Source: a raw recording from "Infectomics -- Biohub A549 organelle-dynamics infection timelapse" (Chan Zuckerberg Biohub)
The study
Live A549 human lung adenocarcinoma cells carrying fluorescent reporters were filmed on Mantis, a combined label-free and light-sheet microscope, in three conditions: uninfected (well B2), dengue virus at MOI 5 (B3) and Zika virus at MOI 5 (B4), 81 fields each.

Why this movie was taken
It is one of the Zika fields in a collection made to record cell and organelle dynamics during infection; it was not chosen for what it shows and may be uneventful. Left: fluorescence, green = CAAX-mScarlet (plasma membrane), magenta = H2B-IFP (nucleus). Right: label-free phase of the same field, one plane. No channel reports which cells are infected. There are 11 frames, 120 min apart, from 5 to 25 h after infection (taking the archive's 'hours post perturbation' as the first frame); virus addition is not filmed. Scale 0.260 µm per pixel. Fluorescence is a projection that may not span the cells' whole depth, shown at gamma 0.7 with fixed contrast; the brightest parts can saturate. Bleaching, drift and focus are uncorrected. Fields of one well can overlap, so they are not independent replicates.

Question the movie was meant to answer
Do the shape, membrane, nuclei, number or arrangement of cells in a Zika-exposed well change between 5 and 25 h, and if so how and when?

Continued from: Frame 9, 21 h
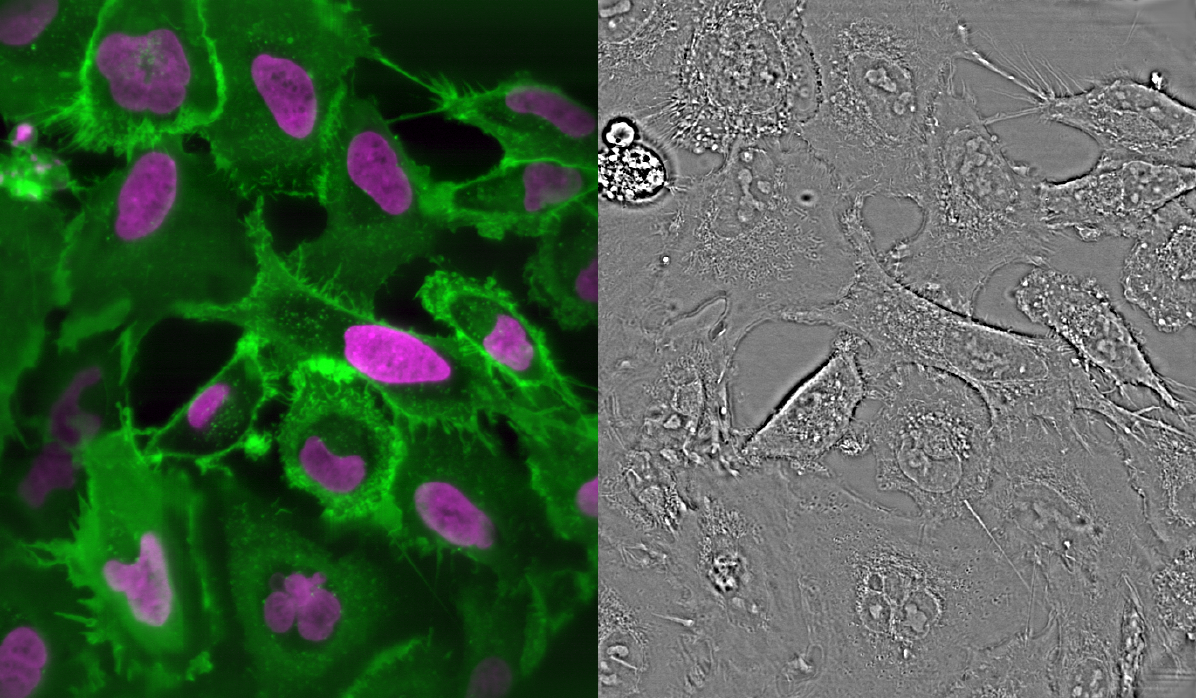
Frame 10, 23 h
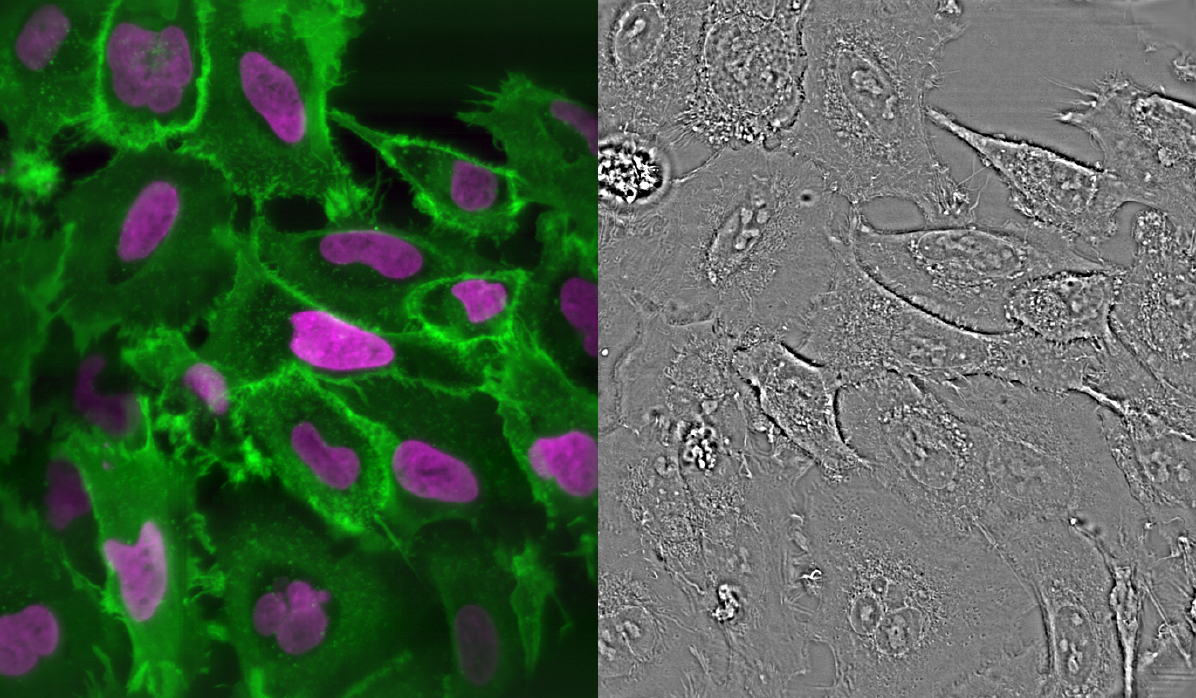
Cells are packing more tightly around what is left of the central gap, with no new nuclear breakdown. An upper cell, probably the one just above the elongated cell, has shifted about 20 µm down against it. The elongated cell's nucleus has slid about 15 µm back toward its lamella, and the two now share a taut CAAX-rich border. Beside them, the ruffle-crowned cell has lost its ruffles and sits wedged in the group, still compact and thick in phase, consistent with protrusion being suppressed by contact.

The former spindle has spread and its bright folds are gone, yet its nucleus remains waisted, as at 19 and 21 h, with granules still beside the waist. A bend that outlasts the cell's rounding and re-spreading fits a persistent body pressing on the nucleus better than passing strain. An ordinary organelle cluster would serve as well as a viral compartment, and infection is not shown.

The upper-left remnant has lost its visible H2B fragments but stays dense in phase, as expected of a corpse. A vesiculated clump at lower left carries only two small H2B puncta and both nearby dim nuclei are intact, so it is probably relocated debris from the first death rather than a third. Those dim nuclei, in contact at 19 and 21 h, now lie apart; they were already separate at 17 h, so they are two nuclei, probably of two overlapping cells, rather than one splitting. No mitotic figure is visible.

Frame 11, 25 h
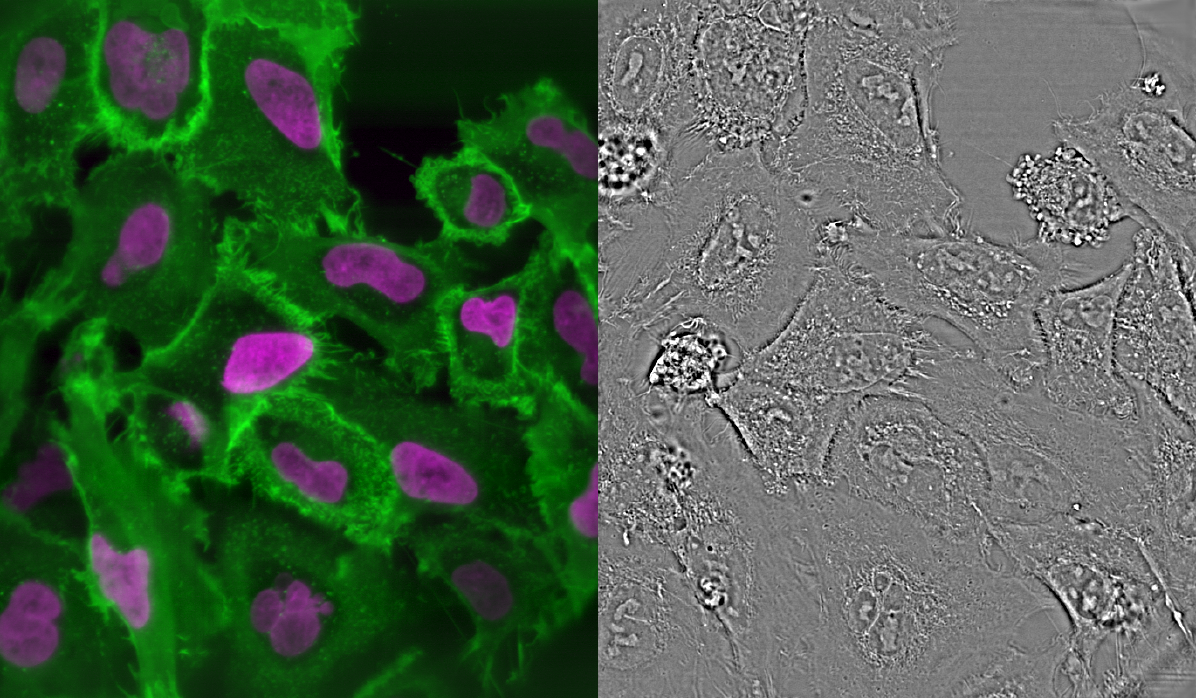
A third cell has died. Of the two dim nuclei at lower left, both intact at 23 h, the upper is gone and the lower persists. At the vacated site lies a new, dense, vesiculated body with patchy CAAX and faint H2B puncta, while the debris clump seen at 23 h is still present separately below it. The loss therefore took less than two hours, as expected of apoptotic breakdown.

At upper right, a tapered cell has withdrawn its long process and become compact, its whole margin beaded with blebs. Its nucleus is indented but intact and uncondensed, so early death or simple contraction fits; no condensed chromosomes support mitotic entry. At lower right, coarse vesicles have gathered beside another dim but intact nucleus, either engulfed or overlying debris or early vacuolation.

The elongated cell's nucleus has moved about 19 µm left, trailing retraction fibres. The small cell beside it now has a thin H2B crescent around CAAX puncta, either compression or limited depth. A left-hand nucleus has budded, probably by deformation.

From 5 to 25 h, cells crowd together, mainly by migration, with three deaths after 13 h and no visible mitosis. Without an infection reporter, no single death here can be assigned to Zika.

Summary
These A549 cells crawl by coupling actin-driven protrusion to cortical contraction, while adhesions resist release at the rear. The CAAX-marked membrane therefore shows ruffles at leading edges and taut cords and retraction fibres behind. From 5 to 13 h, sparse cells migrated into open substrate. The elongated cell repeatedly changed its attachments and probably its direction, its nucleus travelling about 20 to 60 µm between frames and bending and recovering as the pulls on it changed. By 15 h a lower-left cell had died, leaving blebbed debris and H2B fragments. A second cell at upper left had contracted into a blebbed mass by 19 h and had a fragmented nucleus by 21 h. A third, at lower left, died between 23 and 25 h. Survivors kept moving, met neighbours and spread against them, closing most of the gap by 21 h. Visible nuclei rose from about 12 to about 19. Arrivals explain much of this; no mitotic figure was seen, but a division could fall between frames two hours apart.

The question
Partly. The cells in this well do change: isolated, polarised cells at 5 and 11 h become a crowded, mostly spread group at 21 and 25 h, and nuclei in the field increase. Membrane ruffles and retraction fibres come and go with movement, and many nuclear bends and buds are reversible. Breakdown appears only from 15 h, with three deaths seen by 15, 21 and 25 h. The uninfected well helps: two of its fields also crowd over the same hours, so crowding is not viral, but neither shows the dense vesiculated corpses that appear between 15 and 21 h in all four Zika fields compared, one of which overlaps this one. Death is therefore linked to the exposed well, and its timing suits Zika; in other work infected A549 monolayers begin to lose impedance at about 24 h (PMC9431523). That remains an association: each condition is one well, no infected cell is identified, and a well difference is not excluded.

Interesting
First, the large upper-left nucleus grows from about 285 µm² at 15 h to about 460 µm² at 25 h, more than its neighbour, with CAAX puncta over it and coarse phase granules around it. The former spindle's nucleus stays waisted beside granules from 19 to 25 h. In HeLa cells, Zika replication compartments converge beside the nucleus between about 16 and 28 h (PMC10754076), but a centrosomal Golgi–endosome cluster, or spreading, could look alike. The features are clear, their cause uncertain. Staining for dsRNA, NS3, Golgi and centrosome, against uninfected cells, would separate them.

Second, the lowest cell keeps a multilobed, uncondensed nucleus from 17 to 25 h, each lobe outlined in phase, suggesting an earlier failed mitosis rather than strain. An uninfected field holds a similar lasting multilobed nucleus, so this is probably a trait of the line. Lamin and centrosome staining plus DNA content would test its origin.

Third, no mitotic figure was seen here, whereas both uninfected fields show condensed chromosomes in rounded cells. Slowed cycling is possible, but another Zika field contains a mitotic-looking cell at 19 h, and numbers are small. Imaging every 10 minutes with a FUCCI reporter in all wells would test it.

